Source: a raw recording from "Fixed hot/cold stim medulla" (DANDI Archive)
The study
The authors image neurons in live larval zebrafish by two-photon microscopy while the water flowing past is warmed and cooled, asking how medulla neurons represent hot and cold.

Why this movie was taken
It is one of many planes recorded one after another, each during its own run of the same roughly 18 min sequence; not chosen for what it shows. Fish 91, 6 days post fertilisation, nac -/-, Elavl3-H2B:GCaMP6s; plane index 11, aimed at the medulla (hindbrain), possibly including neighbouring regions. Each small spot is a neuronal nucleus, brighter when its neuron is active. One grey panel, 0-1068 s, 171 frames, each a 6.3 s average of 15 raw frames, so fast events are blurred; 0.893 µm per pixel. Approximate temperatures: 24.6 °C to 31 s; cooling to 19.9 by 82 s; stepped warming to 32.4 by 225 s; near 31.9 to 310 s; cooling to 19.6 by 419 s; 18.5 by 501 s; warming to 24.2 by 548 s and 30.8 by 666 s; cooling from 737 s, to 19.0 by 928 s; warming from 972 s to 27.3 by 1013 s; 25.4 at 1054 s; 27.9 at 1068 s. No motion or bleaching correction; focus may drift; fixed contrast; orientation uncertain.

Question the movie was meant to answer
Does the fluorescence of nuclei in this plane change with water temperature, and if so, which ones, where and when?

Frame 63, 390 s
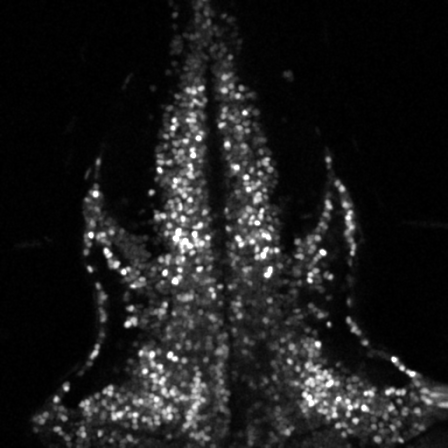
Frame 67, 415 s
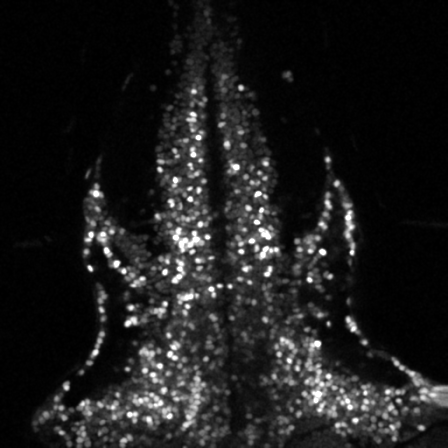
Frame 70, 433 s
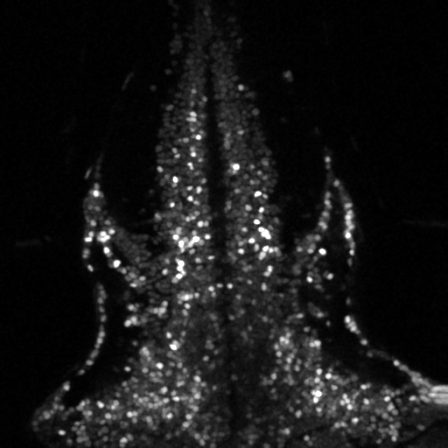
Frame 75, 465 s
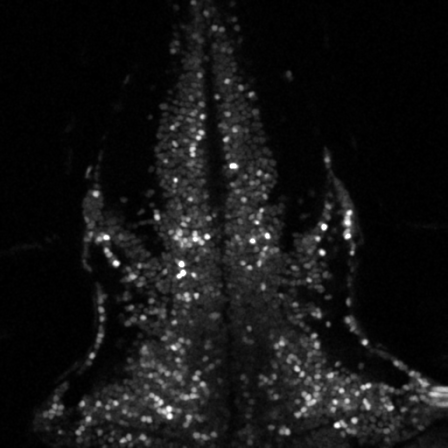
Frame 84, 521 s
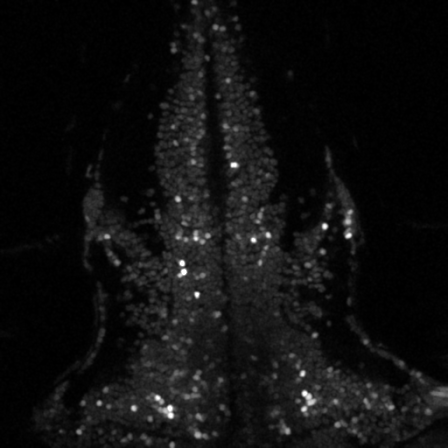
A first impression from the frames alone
Two near-synchronous medullary bursts late in cooling, at different temperatures. Seen: dozens of nuclei brighten in one 6.3 s step at 390 s and again at 911 s in a nearly fixed plane, then many caudal nuclei dim within about 20-25 s while the water is still cooling or cold. The notes put the water at about 23 and 20.6 °C, and the first cooling reached 19.9 °C without such a step. The earlier comparison of other planes of this fish found no step at 390 s. Inference: a shared premotor or arousal command may be fired by accumulated cooling drive. The cause is not visible here.

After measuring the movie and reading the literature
Hindbrain surge late in two of three coolings
As the water around a young zebrafish cooled, hindbrain activity climbed and then, in two of three coolings, about a quarter of the measured nuclei brightened sharply within one 6.3-second frame on both sides; one neighbouring plane and one other fish showed similar late surges, two other recordings showed only gradual change, and the cause is untested.

What cannot be tested comes first. There is no swim record, no raw-frame timing and no repeat of an identical ramp, so neither a motor or arousal command nor accumulation of cooling drive can be shown.

What is seen: nuclei across this hindbrain plane brighten as the water cools, and in two of three coolings the climb ends in a sharp surge. My first count was inflated because I chose nuclei on frames that included the surge. With nuclei chosen on quiet frames, 98 of 445 caudal nuclei jump at 389 s and 119 of 445 at 910 s; the first cooling gave at most 4% in one frame and stable frames outside cooling at most 14%. Eighty nuclei take part both times, against 26 expected, or 35 after allowing for dynamic range. Focus and background do not change. Most of the stepping nuclei, 76 of 98 and 84 of 119, lose over half their gain within 25 s of the peak while the water remains cold.

The surge is the steepest part of a ramp. Nuclei half-rise over several seconds, and 6.3 s averaging can make staggered onsets look simultaneous, though it cannot create the rise. Rostral nuclei step as much as medullary ones. The stated temperatures are interpolated, so their difference is not established.

Repeats are limited. Fish 88 surges at 408 and 917 s (19% and 21%). The next plane of fish 91 does so only at 910 s and more weakly (13%). Plane 3 and fish 85 do not; plane 1 is spoiled by refocusing. Timing shared between separate runs suggests stimulus locking, but across few events.

I favour a broad cold response with steep late recruitment and later decline, at about 0.5. At 389 s only 16 of 98 stepping nuclei were new joiners. At 910 s, however, 73 of 119 were, which favours an added premotor or arousal ensemble; I give that 0.35. Small displacement at the steps cannot be separated from thermal drift. A history-dependent threshold is the most novel reading, but matched-time levels support it in 2 of 5 usable movies and not in 3.

The nearest paper I opened, PMC8996001, already reports a cooling-induced hindbrain calcium surge in larval zebrafish, at 11 °C and sustained while cold. What is left as new is a milder, partial surge that declines in the cold. The dataset record does not mention it, and no source paper was found. Tail recording with raw frames and repeated identical ramps would settle the cause.

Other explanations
1. Premotor, struggle or arousal episode added to the cold ramp (about 0.35). For: 73 of 119 stepping nuclei at 910 s are new joiners (26 of 59 in plane 10, 14 of 58 in fish 88); bilateral, whole field; the same nuclei recur in the main movie; y displacement is largest near the step (-0.7 and -0.6 px) then stops. Against: -0.6 px also at 904 s; displacement is inseparable from thermal drift seen in every movie; only 16 of 98 joiners at 389 s; recurrence is weaker elsewhere (partial r 0.18 in plane 10, 0.19 in fish 88). No motor record.
2. Ionic or metabolic calcium surge, as proposed at 11 °C (about 0.1). Against: a minority steps, no consistent front (onset v y r=0.13, 0.15 in main; -0.22, -0.13 in fish 88), and activity falls while cold. A fast front within 6.3 s cannot be ruled out.
3. Focus, motion or gain artefact, or indicator temperature dependence (about 0.05 together): checks speak against.
'Different temperatures' is not established: 22.9 and 20.6 °C are interpolations of a simplified trace. In planes 11 and 10 tissue drift bottoms at 389-395 s, before the labelled ramp end, suggesting (inference only) colder water at 390 s; planes 3 and 1 drift until about 408-414 s, against that inference.
'Accumulated cooling drive' is untested.

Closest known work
PMC8996001 (opened) is nearest: gradual cooling of larval zebrafish to 11 °C gives a widespread calcium surge in pretectum and hindbrain, starting within about 30 s (hindbrain mean 32 s), variable across neurons, gone within about 2 min after cooling ends. Same: two-photon calcium imaging, hindbrain, broad cooling-locked surge. Differs: much colder; stays elevated while cold; authors suggest it may be spreading depolarisation. Left as new: at about 18-23 °C a minority of nuclei, largely the same ones in two coolings of the main movie, steps late and declines in the cold.
PMC6292811 (opened): Xenopus hindbrain neurons accumulate excitation to swim threshold after touch; analogy only.
PMC9358291 (opened): Drosophila cold neurons; slow cooling of about -0.1 °C/s gives no distinct peak, mostly gradual increase; different animal and peripheral cells.
PMC12151342 (opened): zebrafish temperature behaviour and models; the passages I read report no such burst.
PMC9889708 (abstract only): cooling reduces Xenopus tadpole locomotion.

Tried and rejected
My own first nucleus selection (circular; replaced in a check, fractions fell from 34/39% to 22/27%). Focus jump, gain change and saturation as sole causes; a consistent wave front. Displacement as proof of movement: confounded with thermal drift. Plane 1 jumps at 62 and 898 s as replicates: they coincide with refocusing. Reader's 'no 390 s step in other planes': with independent nuclei this is right for planes 10 (only a slow 389-408 s rise), 3 and 1 of this fish. General history dependence: fails in 3 of 5 usable movies.

